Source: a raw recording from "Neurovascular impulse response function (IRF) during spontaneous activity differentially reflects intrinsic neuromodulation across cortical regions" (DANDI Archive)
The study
The authors use widefield imaging of dorsal cortex in awake, head-fixed mice to ask whether the coupling between spontaneous neuronal activity and blood signals depends on neuromodulators (norepinephrine, acetylcholine). Single cells are not resolved.

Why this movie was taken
It is one of many resting-state recordings and was not chosen for what it shows; it may be uneventful. Male Thy1-jRGECO1a mouse Thy1_293, window over one hemisphere, anterior up (possibly rotated or mirrored), with an implanted electrode array whose edges may show. No stimulus. Left: neuronal calcium (jRGECO1a, -7.5 to +10.9% dF/F). Middle: acetylcholine (GRAB-ACh, -13.9 to +44.0%). Right: total haemoglobin, i.e. blood volume (-2.0 to +3.2 uM). All show the same field as change from each pixel's clip median; brighter is more. The clip covers 0-54 s in 181 frames (0.3 s apart), from a 10 Hz recording; in the middle and right panels every second frame is interpolated. Fluorescence was corrected for haemoglobin, but vessel artefacts can remain; motion and bleaching were not corrected. Body movement, logged in 2 s means, was raised at 30-32 s and from 46 s to the end; whisking was also raised then. Pupil was 26-35% of eye diameter. No spatial scale.

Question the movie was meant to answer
How do calcium, acetylcholine and blood volume vary over the cortex during spontaneous activity, and how do they relate to each other and to arousal?

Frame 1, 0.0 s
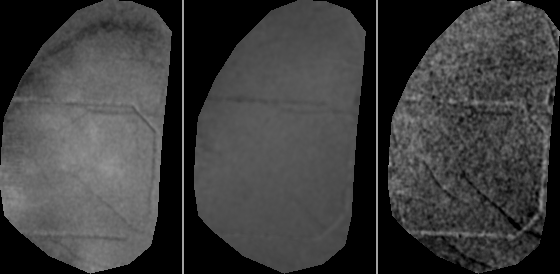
The system is the dorsal cortex of one hemisphere in an awake mouse, where neurons, a neuromodulator and blood vessels interact. jRGECO1a, driven by Thy1, mainly reports calcium in pyramidal neurons, summed over many cell bodies, dendrites and axons. GRAB-ACh reports extracellular acetylcholine, released in cortex largely by basal forebrain axons whose firing is known to rise with arousal, whisking and movement. Total haemoglobin reports blood volume: active neurons, interneurons and astrocytes signal to arteriolar smooth muscle, which typically dilates the vessels a second or so later, while neuromodulators can also act on vessel tone. The recording asks how tightly these three vary together without a stimulus.

The animal starts in a quiet state, with no raised movement logged and a fairly small pupil. Acetylcholine is nearly uniform and only about 4% dF/F above its clip median, so no cholinergic surge is under way. Calcium is patterned: central and posterior cortex sit modestly above a dark anterior band, suggesting regional populations in different phases of spontaneous activity. Blood volume is below its median over central and posterior cortex and closer to it anteriorly and laterally, so it does not match calcium at this instant, perhaps because it reflects earlier activity. The sharp straight lines are array edges, not cortical activity.

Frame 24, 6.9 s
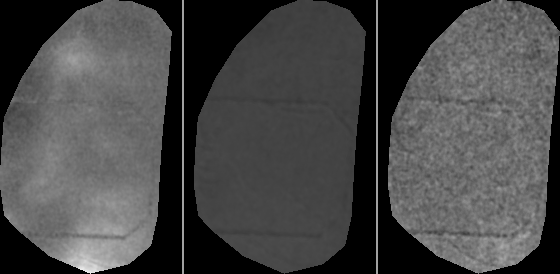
Cortical populations are taking turns being active in the quiet animal, and their broadest burst is accompanied by small changes in acetylcholine and then in blood. Pyramidal-cell calcium reorganises within about a second: the low anterior band gives way to an anterolateral rise at 0.6 s and a weaker one at 2.4 s, posterolateral patches appear at 3.6 s, and calcium rises broadly at 5.7 s, most strongly at the posterior margin (about +6% dF/F). Array edges gain bright and dark flanks at 5.7 s, so brain displacement may inflate that rise, but posterior calcium and a new anterior focus stand out at 6.9 s with fainter edges. These are probably spontaneous network events.

Acetylcholine wavers by 2-4% dF/F almost uniformly. It rises from 0.4 to 3.9% between 5.4 and 6.0 s, around the broad burst and while blood volume is flat, then falls back. In a comparable two-sensor system jRGECO1a contributes only 3-9% of the GRAB-channel light (PMC11177117), too little for this rise, so a small release is possible.

Blood volume fluctuates almost field-wide, high at 0.6-1.2 s and low at 1.8 and 3.6 s. At 6.6 s, about a second after the burst, it is up everywhere and slightly more at the posterior margin.

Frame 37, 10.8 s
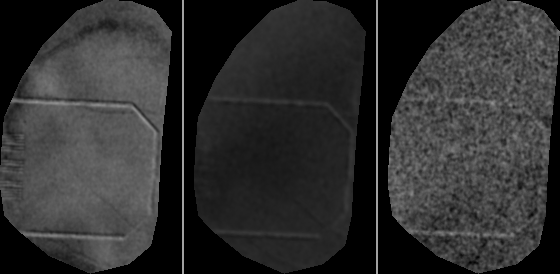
Cortical pyramidal cells fire two brief bursts a second apart, and a blood-volume surge follows about a second later. The first, at 7.2 s, is concentrated at the posterior margin, with a weaker anterior focus. Lateral patches follow at 7.5 s, then at 8.1 s a broad rise that is strong in central-to-medial cortex as well as posteriorly; by 9.0 s that region is low and activity sits at the anterior and lateral margins. Sharp array edges suggest some displacement, but they cannot readily explain such smooth, regional rises.

Blood volume brightens first in posterior vessels at 7.2-8.1 s, then across the field, peaking at 9.0 s at about +2 uM posteriorly and +1 uM elsewhere, with a branching, probably pial, network standing out. The lag and the posterior emphasis match the preceding calcium, which fits neurovascular coupling through arteriolar dilation. Blood volume drops below its earlier level by 10.2-10.8 s.

Acetylcholine rises field-wide by about 4.6% dF/F between 7.8 and 8.4 s, with the broad burst, and turns down before blood volume peaks. A small release is plausible, although residual haemoglobin signal could add to it. It then falls to well below its starting level by 10.8 s, most clearly centrally, too abruptly for bleaching alone; waning release is likely.

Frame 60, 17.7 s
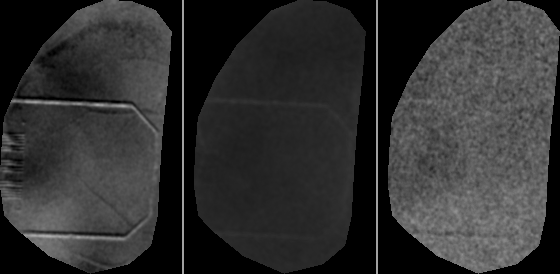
Pyramidal-cell populations swing between deep local silences and rebounds, and a lateral silence is followed by a local fall in blood volume. The anterior and lateral rim falls at 11.4 s and rebounds in an anterolateral burst at 11.7 s. Weaker rises follow, including an anterolateral focus at 13.2 s and a broad rise at 14.4 s. At 16.5 s a low region wraps around the anterior and lateral margins, and at 16.8 s it spreads across anterior, lateral and central cortex, sparing the posterior: average calcium drops to about -4.5% dF/F. Lateral cortex rebounds at 17.1 s, then falls again at 17.4-17.7 s. The ragged anterior rim may be partly vessel or motion artefact, but the smooth silence behind it is neuronal in shape.

Blood volume becomes low laterally and centrally from about 16.8 s and stays so at 17.7 s, while posterior cortex stays higher. Its map closely resembles the 16.8 s silence about a second later, so reduced neuronal drive probably let local vessels constrict.

Acetylcholine stays below its median but is not flat. It recovers to -2.8% by 12.0 s, dips to -7.3% at 13.8 s, rises briefly at 15.0 s, most in anterior cortex (by about 7%), and sinks to -8.2% at 16.8 s. Blood volume hardly changes at 13.8 s, so haemoglobin alone explains these swings poorly; small changes in release are possible.

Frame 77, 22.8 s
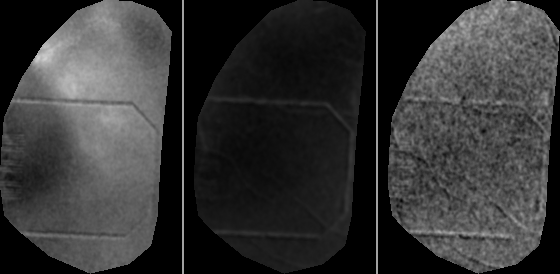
Pyramidal-cell populations across the cortex fall silent together and then become active again, a synchrony typical of quiet wakefulness with low cholinergic tone. At 18.6 s calcium drops almost everywhere, deepest in central and medial cortex (about -7% dF/F), sparing only small anterolateral and posterolateral patches. Lateral cortex recovers at 20.1 s and the anterolateral rim at 20.4 s. Lateral and central cortex then fall silent at 21.9 s, and by 22.8 s an active anterior-to-medial territory borders the still-low lateral cortex sharply, probably because neighbouring networks receive different recurrent or thalamic drive.

Blood volume follows with a delay. It is lowest laterally at 18.6 s, after the preceding lateral silence, low at 20.4 s, and rises anteriorly and anterolaterally by 21.6-21.9 s, where calcium had peaked at 20.4 s. This 1-2 s lag supports neurovascular coupling. At 22.8 s central and posterior blood volume is low even medially, where calcium is now high; the same lag can explain this, because that medial territory was silent at 21.9 s.

Acetylcholine wavers by 3-4% dF/F, with brief recoveries at 19.2 and 21.6 s, and is back near its lowest so far by 22.8 s. No large cholinergic surge accompanies the calcium swings. Waning release is plausible; bleaching could add to the slow fall.

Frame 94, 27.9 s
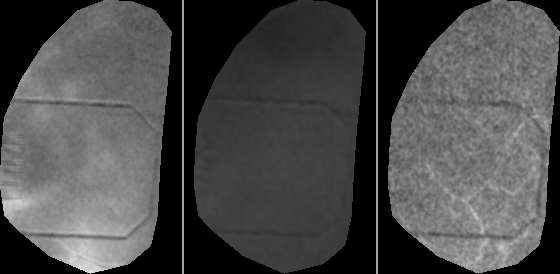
Cholinergic tone turns upward while cortical activity shifts from the anterior and lateral margins to posterior cortex, possibly an early shift out of quiet wakefulness. Anterior and anterolateral foci at 23.7 s give way to deep silence across anterior and lateral cortex at 24.6 s, then a strong but compact rebound at 25.2 s at the lateral and anterior margins. From 26.1 s calcium is briefly more even; posterior cortex then builds from 27.0 s, and by 27.9 s the posterior margin is strongly active (about +6% dF/F).

Acetylcholine bottoms out at 23.4-24.9 s and at first climbs slowly, by about 5-6% in central and posterior cortex by 27.0 s while anterior cortex hardly moves. Then it rises steeply everywhere, by about 6% between 27.0 and 27.9 s. Basal forebrain axons are probably releasing more transmitter, which is known to desynchronise cortex, though this order does not prove cause. The recovery argues against bleaching as the main reason for the earlier fall.

Blood volume rises slowly from its low at 23.7 s. After the 25.2 s rebound it rises slightly in lateral cortex but not anteriorly, a weak local match. Posterior vessels and tissue fill from 27.6 s, within about a second of the start of the posterior calcium rise, which fits local dilation.

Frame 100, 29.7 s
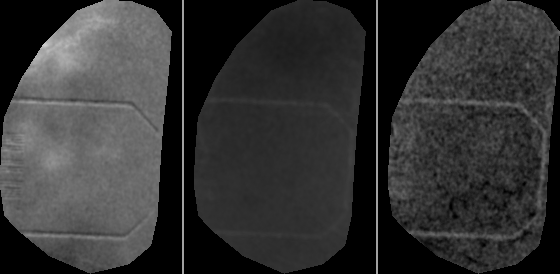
Blood drains quickly from the cortical vessels while pyramidal-cell activity moves forward. Calcium peaks at the posterior margin at 28.2 s (about +8% dF/F), then collapses there by 28.8 s. Activity persists laterally and anterolaterally, flares briefly at the anterior and lateral edges at 29.4 s, and leaves an anterolateral band plus compact central-lateral foci at 29.7 s, probably separate local networks taking turns.

Blood volume peaks at 28.2 s, most posteriorly and with branching vessels standing out, then falls across the whole field from about +0.8 to -1.0 uM by 29.4 s, and some posterior and medial vessel segments end up darker than their surroundings. The posterior excess fits a response to the posterior burst, but the fall spans both active and silent cortex, so local neuronal drive explains it poorly. A shared vascular cause, such as vessel tone or venous pressure, is possible. The array edges stand out bright mainly because they carry no blood while the tissue around them empties, so they do not by themselves show displacement.

Acetylcholine slips back by about 5% dF/F in step with blood volume, so residual haemoglobin signal may contribute to this fall. No cholinergic surge is visible just before the movement logged from 30 s.

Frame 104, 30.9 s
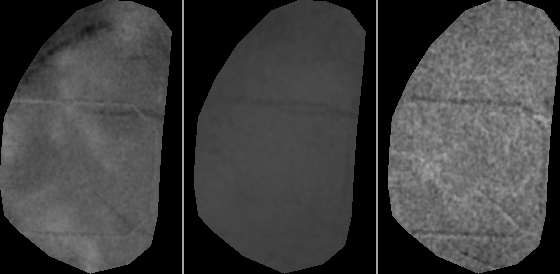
The animal begins to move: acetylcholine and blood volume climb while pyramidal-cell activity passes through a brief lull. Calcium first collapses along the anterior and lateral margins at 30.0 s, just where it had been high, and rises in central-to-medial cortex at 30.3 s. By 30.9 s calcium is lower and more even, apart from faint central streaks, a posterior patch and a low anterolateral rim, part of which may be vessel or motion artefact.

Acetylcholine rises by about 6% dF/F between 30.0 and 30.9 s, fastest in the anterior half, so it becomes nearly uniform as anterior cortex catches up. Basal forebrain axons probably release more transmitter as movement begins, although movement is logged too coarsely to order the two.

Blood volume rises laterally first, is back at or above its median over most of the cortex by 30.6 s, including where calcium had fallen, and reaches the posterior margin last, after 30.6 s. Such a fast and widespread refill suggests a shared vascular or pressure change rather than local coupling alone; because acetylcholine rises with it, imperfect haemoglobin correction could contribute to part of that rise.

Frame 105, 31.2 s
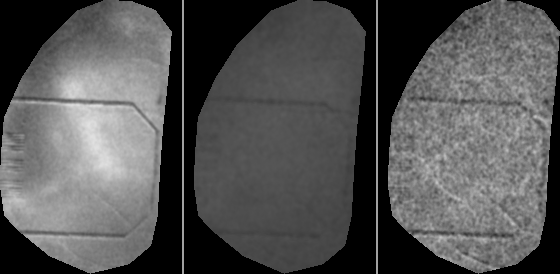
Pyramidal cells across much of the hemisphere become active together within 0.3 s, during the logged movement. Calcium climbs almost everywhere, most strongly in an oblique band from anterolateral to central-medial cortex. The faint central streaks at 30.9 s lay along this band, so they were probably its onset. Lateral cortex and the anterolateral rim rise less. Sensory feedback and motor commands from the moving body may drive the band, perhaps through limb and trunk areas. The array edges look dark mainly because they do not fluoresce while the cortex around them brightens, and displacement does not readily explain so smooth a band.

Acetylcholine rises a further 2-3% dF/F, somewhat more anteriorly than posteriorly and without a matching band, so local release does not appear to shape the burst. Blood volume continues its modest rise, to about +0.5 uM, without a focus; any vascular response to this burst would be expected about a second later.

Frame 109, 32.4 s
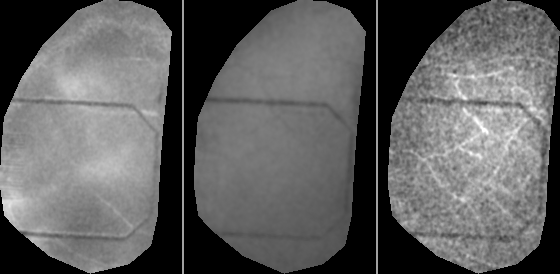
Pyramidal cells in central-to-medial cortex fire an intense burst and then a weaker second pulse, and the vessels supplying that territory fill. The oblique band concentrates into a medial focus that passes the top of its displayed range at 31.5 s and shrinks to a small central-medial patch by 31.8 s. At 32.1 s calcium rises again, in central-medial, anterolateral and posterior-margin cortex, and by 32.4 s it has weakened without returning to its quiet level. Recurrent excitation probably sustains each pulse until inhibition curbs it, with movement as a likely drive.

Blood volume in central-to-medial cortex climbs from about +0.6 to +1.6 uM between 31.2 and 32.4 s, when a branching vessel network stands out, about a second after the calcium peak, while anterior blood volume falls. That delay and location fit dilation of pial arterioles, giving stronger evidence of local coupling than the widespread refill at 30.6 s.

Acetylcholine climbs steadily, about twice as fast anteriorly (+8-10% dF/F) as posteriorly (+4-5%), even though anterior blood volume drops. This dissociation makes imperfect haemoglobin correction an unlikely explanation; basal forebrain release accompanying the recent movement is more likely, with sensor kinetics smoothing its time course.

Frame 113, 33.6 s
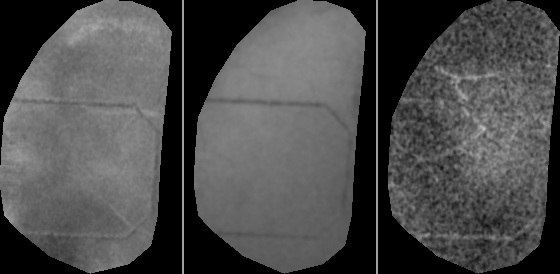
Pyramidal cells along the oblique band fire a third pulse as body movement subsides, and acetylcholine reaches its peak. At 32.7 s calcium is highest in two foci, one anterolateral and one central-medial, within a broader rise that includes posterior cortex. Both fade by 33.3 s, and posterior and lateral-central cortex quieten by 33.6 s. The paired foci probably belong to one recurrently connected sensorimotor network.

Blood volume falls across anterior, lateral and posterior cortex from 33.0 s, but central-to-medial tissue near the medial focus stays relatively full. Its smooth persistence there fits local dilation sustained by the run of pulses. The central-anterior vessel branch stays well above its surroundings, so it probably did dilate, while the fainter lateral and posterior branches empty along with the tissue around them.

Acetylcholine peaks at about 33.0 s, at +12% dF/F on average and +18% anteriorly, and has begun to fall by 33.6 s as movement ends. Blood volume starts falling before that peak, so residual haemoglobin does not readily explain the rise; release probably wanes and the transmitter is cleared.

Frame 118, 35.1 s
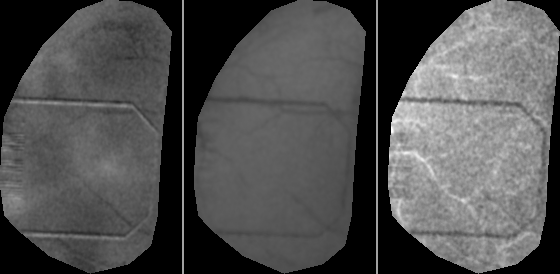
Blood refills the whole window as the post-movement acetylcholine continues to fall, while pyramidal cells revisit the medial part of their network. A central-medial calcium focus brightens again at 34.2 s (about +2.5% dF/F), then weakens by 35.1 s as anterior and lateral calcium falls, which suggests modest recurrent reactivation without a new recorded bout of movement.

Blood volume bottoms out at 34.2 s at about -0.9 uM, still relatively full medially, then climbs everywhere to about +1.1 uM by 35.1 s, most strongly laterally. A vessel running from the lateral margin toward posterior-central cortex fills progressively, probably a pial artery. Because the refill is global and spares no quiet tissue, a focal response to the last pulse is not distinguishable. Delayed movement-related dilation or modulatory control of vessel tone is possible; sideways displacement could sharpen the vessel but would not fill smooth tissue.

Acetylcholine falls steeply until 34.2 s and more slowly as the blood refills, so waning release with clearance is plausible, with residual haemoglobin signal perhaps altering its rate. Dark vessels emerging in the acetylcholine map show that some absorption remains uncorrected.

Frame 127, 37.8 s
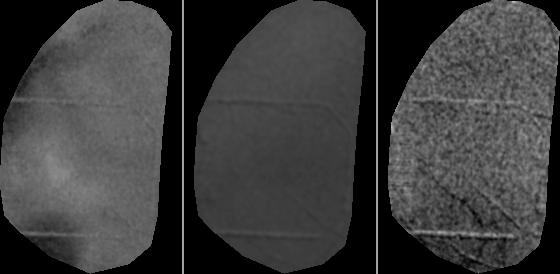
The cortex settles into a lower cholinergic state while blood volume overshoots and drains, and pyramidal-cell activity moves from medial to lateral networks. The medial calcium focus fades by 35.4 s. A broad, modest rise follows at 36.0 s, strongest in lateral-central cortex and along the anterior margin, then shifts posterolaterally by 36.6 s. By 37.8 s a lateral-central focus has returned between quiet anterolateral and posterolateral territories.

Blood volume peaks at 35.4 s at about +1.5 uM, plunges to -0.6 uM by 36.6 s, most deeply posteriorly, partly recovers by 37.2 s and dips again. The plunge spares no active tissue, so shared recoil of vessel tone or venous pressure is likelier than local silence. The recovery trails the 36.0 s calcium rise by about a second, but its lack of focus makes coupling uncertain. The vessel that filled toward posterior-central cortex empties with the tissue around it and looks dark along its posterior course.

Acetylcholine declines overall without a focal pulse and ticks up slightly at 36.6 s despite the blood-volume trough; waning release and clearance probably dominate.

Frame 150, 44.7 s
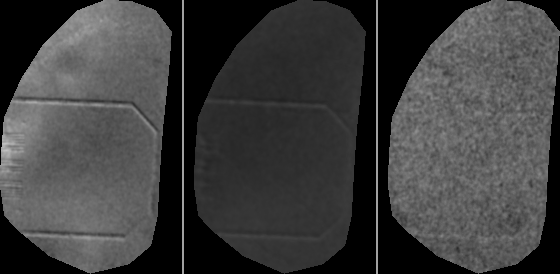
The cortex sinks back into a quiet, low-acetylcholine state while pyramidal-cell populations alternate in smaller swings than before the first movement. Faint anterior and lateral calcium foci at 39.0 s give way to a broad, modest rise at 40.2 s with a lateral-central focus that is strongest at 40.5 s. The anterior and lateral rim falls at 40.8 s; by 41.4 s most of the cortex is low, sparing a posterior patch, then lateral cortex rebounds at 42.3 s. An anterolateral population falls silent at 43.5-43.8 s, dips again at 44.4 s and recovers by 44.7 s, probably as local recurrent excitation lapses and returns.

Blood volume is high at 39.0 and 41.4-42.0 s and low at 40.2-40.8 and 43.2-43.8 s, nearly field-wide. The 41.4 s peak could be a delayed response to the broad calcium rise, but it has no lateral-central focus. Swings this fast exceed typical slow vasomotion, so breathing or another shared pressure change may contribute.

Acetylcholine falls to about -2% dF/F at 40.2 s, mostly centrally, rebounds to +2.5% by 42.0 s with blood volume, suggesting some residual haemoglobin signal, then keeps falling through 44.7 s although blood volume recovers. Waning release probably dominates, with no cholinergic rise yet before the movement logged from 46 s.

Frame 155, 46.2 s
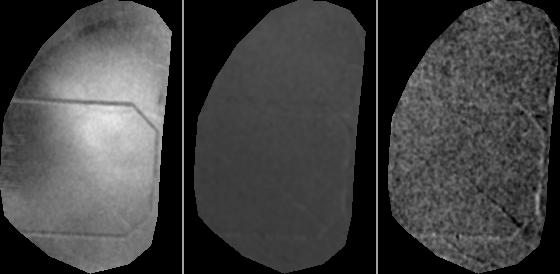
The cortex moves out of its quiet state as body movement begins: scattered pyramidal-cell populations give way to one large medial burst, and acetylcholine turns upward. At 45.6 s calcium is high in separate anterior-medial, anterolateral, lateral and posterolateral foci around a quiet central territory. By 45.9 s a central-medial focus joins a lateral-central one, and by 46.2 s activity fills central-to-medial cortex and spreads anteriorly while the lateral and anterolateral margins fall silent. This overlaps the medial end of the band active in the earlier movement bout, so the same sensorimotor network is probably recruited by motor commands or limb feedback.

Acetylcholine is low until 45.6 s, then climbs everywhere, by nearly 10% dF/F anteriorly and about 4% posteriorly by 46.2 s, consistent with widespread basal forebrain release that is stronger toward the front. Interpolation and coarse movement logging prevent ordering it against the burst or movement.

Blood volume drifts down slightly across the field from 45.3 s, before the burst, so it is not its vascular response. It is flat between 45.6 and 46.2 s, so haemoglobin absorption cannot account for the acetylcholine rise. Dark posterior-medial vessel lines may partly reflect displacement.

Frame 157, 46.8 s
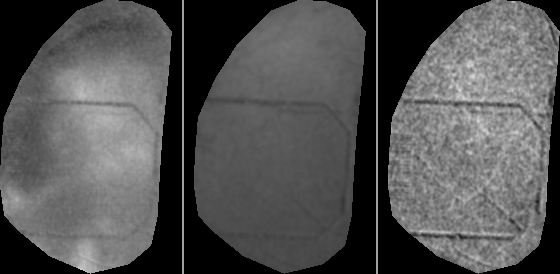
Pyramidal cells bring the medial burst to a peak and largely end it within about half a second, while acetylcholine keeps rising with movement. At 46.5 s calcium passes the top of its displayed range in a compact central-medial focus, and the posterior margin joins in strongly. By 46.8 s the burst has broken into weaker anterior-central and medial patches plus small posterolateral and posterior-margin foci, while lateral cortex stays slightly below its median. This rapid fall probably reflects inhibition recruited by the burst, as in the earlier movement bout, although medial calcium stays above its quiet level.

Acetylcholine rises about twice as much in anterior cortex as posteriorly, as it did in the earlier movement bout, so basal forebrain release or clearance probably differs regionally during movement.

Blood volume refills across the whole field by 46.8 s, in quiet lateral cortex too. It is too fast and widespread for coupling to the medial burst alone, so a shared pressure or vascular change is likely. Array edges now show paired bright and dark flanks, so displacement also sharpens the fine vessel lines.

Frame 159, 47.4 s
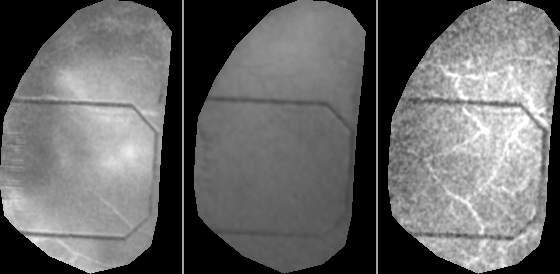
Arteries over central-to-medial cortex fill about a second after the medial burst, repeating the sequence of the earlier movement bout. A branching, probably pial, network emerges at 47.1 s and is much stronger by 47.4 s, together with the medial tissue around it, which reaches about +2.2 uM, while far-anterior and lateral blood volume stays lower. This emphasis on the recently active territory fits arteriolar dilation through neurovascular coupling. Vessels rise together with the tissue beside them and most branches lack a dark flank, so displacement alone explains this poorly, though it probably sharpens them.

Pyramidal cells reignite meanwhile: medial calcium is weaker at 47.1 s, when the posterior margin is active, then the central-medial focus and an anterolateral one return at 47.4 s. These paired foci resemble those at 32.7 s, supporting one recurrently connected network, probably re-engaged by continuing movement.

Acetylcholine keeps rising, still highest anteriorly and increasing elsewhere too, without a medial focus, consistent with broad basal forebrain release.

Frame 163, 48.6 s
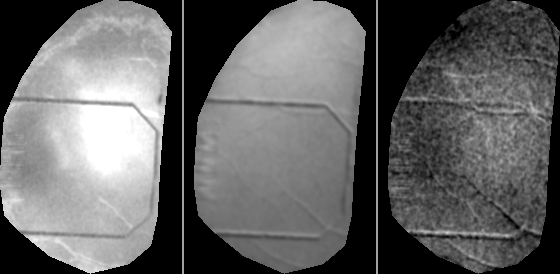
Central-to-medial pyramidal cells fire a third and broader burst while movement continues, so the sensorimotor network is being re-engaged repeatedly. The anterolateral focus stays strong at 47.7 s as the medial one weakens, and both fall by 48.0 s, leaving mainly a posterior-margin patch. Both territories return to moderate activity at 48.3 s, then the medial one passes the top of its displayed range over a wide area by 48.6 s, within a general rise that is weakest laterally but reaches there too. Recurrent excitation probably restarts once inhibition wanes, with motor or limb input as a likely trigger.

Blood volume drains from its 47.4 s peak, most deeply in lateral and anterior cortex, while medial tissue stays relatively full, as it did after the pulses of the earlier bout. This favours lingering local dilation beneath a shared fall. By 48.6 s paired bright and dark flanks along the posterior array edge show displacement, which probably accounts for some dark posterior lines.

Acetylcholine climbs everywhere, still highest anteriorly, without a medial focus. Because it rises while blood volume falls, and earlier rose while blood volume climbed, continuing basal forebrain release explains it better than haemoglobin does.

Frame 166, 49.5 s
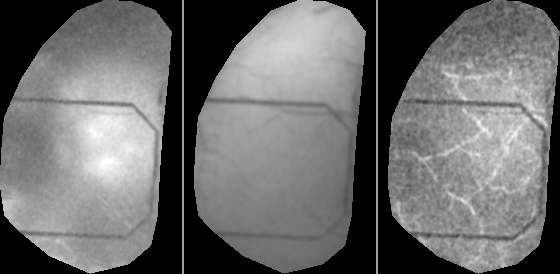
Vessels over central-to-medial cortex fill again about a second after the third pyramidal-cell burst, the same sequence seen after the earlier medial bursts. Blood volume recovers from 48.6 s, and by 49.5 s a branching, probably pial, network stands out sharply across central, medial and posterior-central cortex, while far-anterior and lateral tissue stays lower. Several branches are already faintly bright at 48.9 s and brighten in step with the tissue around them, so arteriolar dilation by neurovascular coupling is likely. Displacement and the smoother interpolated frame at 49.5 s probably sharpen them.

Pyramidal cells do not fall silent between bursts. Calcium eases at 48.9 s, leaving a small lateral-central focus beside still-active medial cortex (about +9% dF/F), rises again medially at 49.2 s, then narrows to two adjacent medial foci at 49.5 s as anterior and lateral calcium drops. Recurrent excitation and inhibition, or rhythmic drive from the moving body, probably keep medial cortex in this raised state.

Acetylcholine keeps rising, most anteriorly, even as blood refills, so a fall in blood volume does not explain its climb; sustained basal forebrain release fits better.

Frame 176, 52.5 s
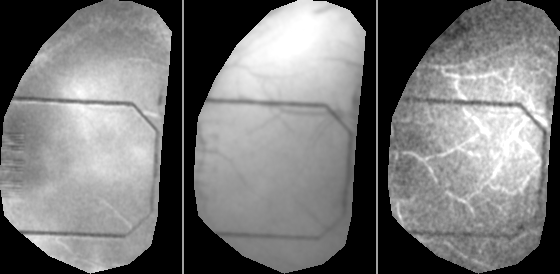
Pyramidal-cell bursts during continued movement merge into nearly sustained medial activity, and the medial vessels fill further. Calcium falls to about half at 49.8-50.1 s, then passes the top of its displayed range in central-to-medial cortex at 50.4 s. It stays at about +9-11% dF/F through 52.2 s, with small peaks at 51.3-51.6 and 52.2 s and an anterolateral focus joining in. It weakens by 52.5 s to about +7%, leaving an anterior-central focus. Lateral cortex is less active than medial cortex but is also raised, at about +2-4%.

Blood volume dips anteriorly and laterally at 50.4 s, while medial tissue and its branching vessels stay near +2 uM and climb to about +2.6 uM at 52.5 s. This match to the active territory, with the lag seen before, favours summed arteriolar dilation. Vessels and tissue rise together, so displacement alone fits poorly, although the array edges show that it is present.

Acetylcholine passes the top of its displayed range anteriorly, so any plateau there is hidden, and rises a further 3-4% in central and posterior cortex. The steep front-to-back difference means that release, innervation or clearance probably differs regionally. Dark vessels in its map suggest residual absorption contributes, though not enough for the whole rise.

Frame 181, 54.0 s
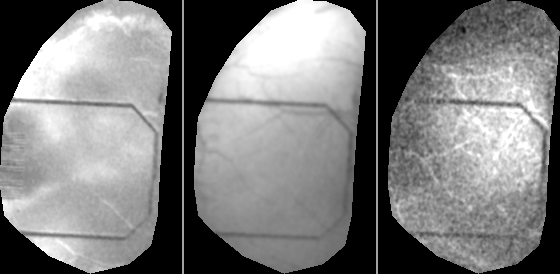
Pyramidal-cell activity shifts emphasis from the medial network to the anterolateral margin, while the medial vessels begin to empty. A central-medial calcium focus peaks at 52.8 s, spreads through central-to-medial cortex by 53.1 s and eases by 53.7 s to about +7% dF/F, still well above its quiet level. At 54.0 s the anterolateral and anterior margins surge to the top of their displayed range, with a lateral-central patch beside them and a quieter anterior-central zone. This may be a separate sensorimotor network joining the movement, but the ragged anterior rim probably contains vessel or motion artefact, and the surge is seen in the last frame only.

Medial blood volume peaks near 52.8 s at about +2.9 uM, following the 50.4-52.2 s run of activity, then drains slowly to about +2.4 uM. Vessels and tissue dim together, which supports real emptying. Medial tissue remains relatively full, but the 52.8 s burst evokes no new surge before the clip ends.

Acetylcholine levels off over central and posterior cortex, while the anterior area at the top of its displayed range keeps widening. Release therefore probably continues most strongly toward the front, and elsewhere balances clearance.

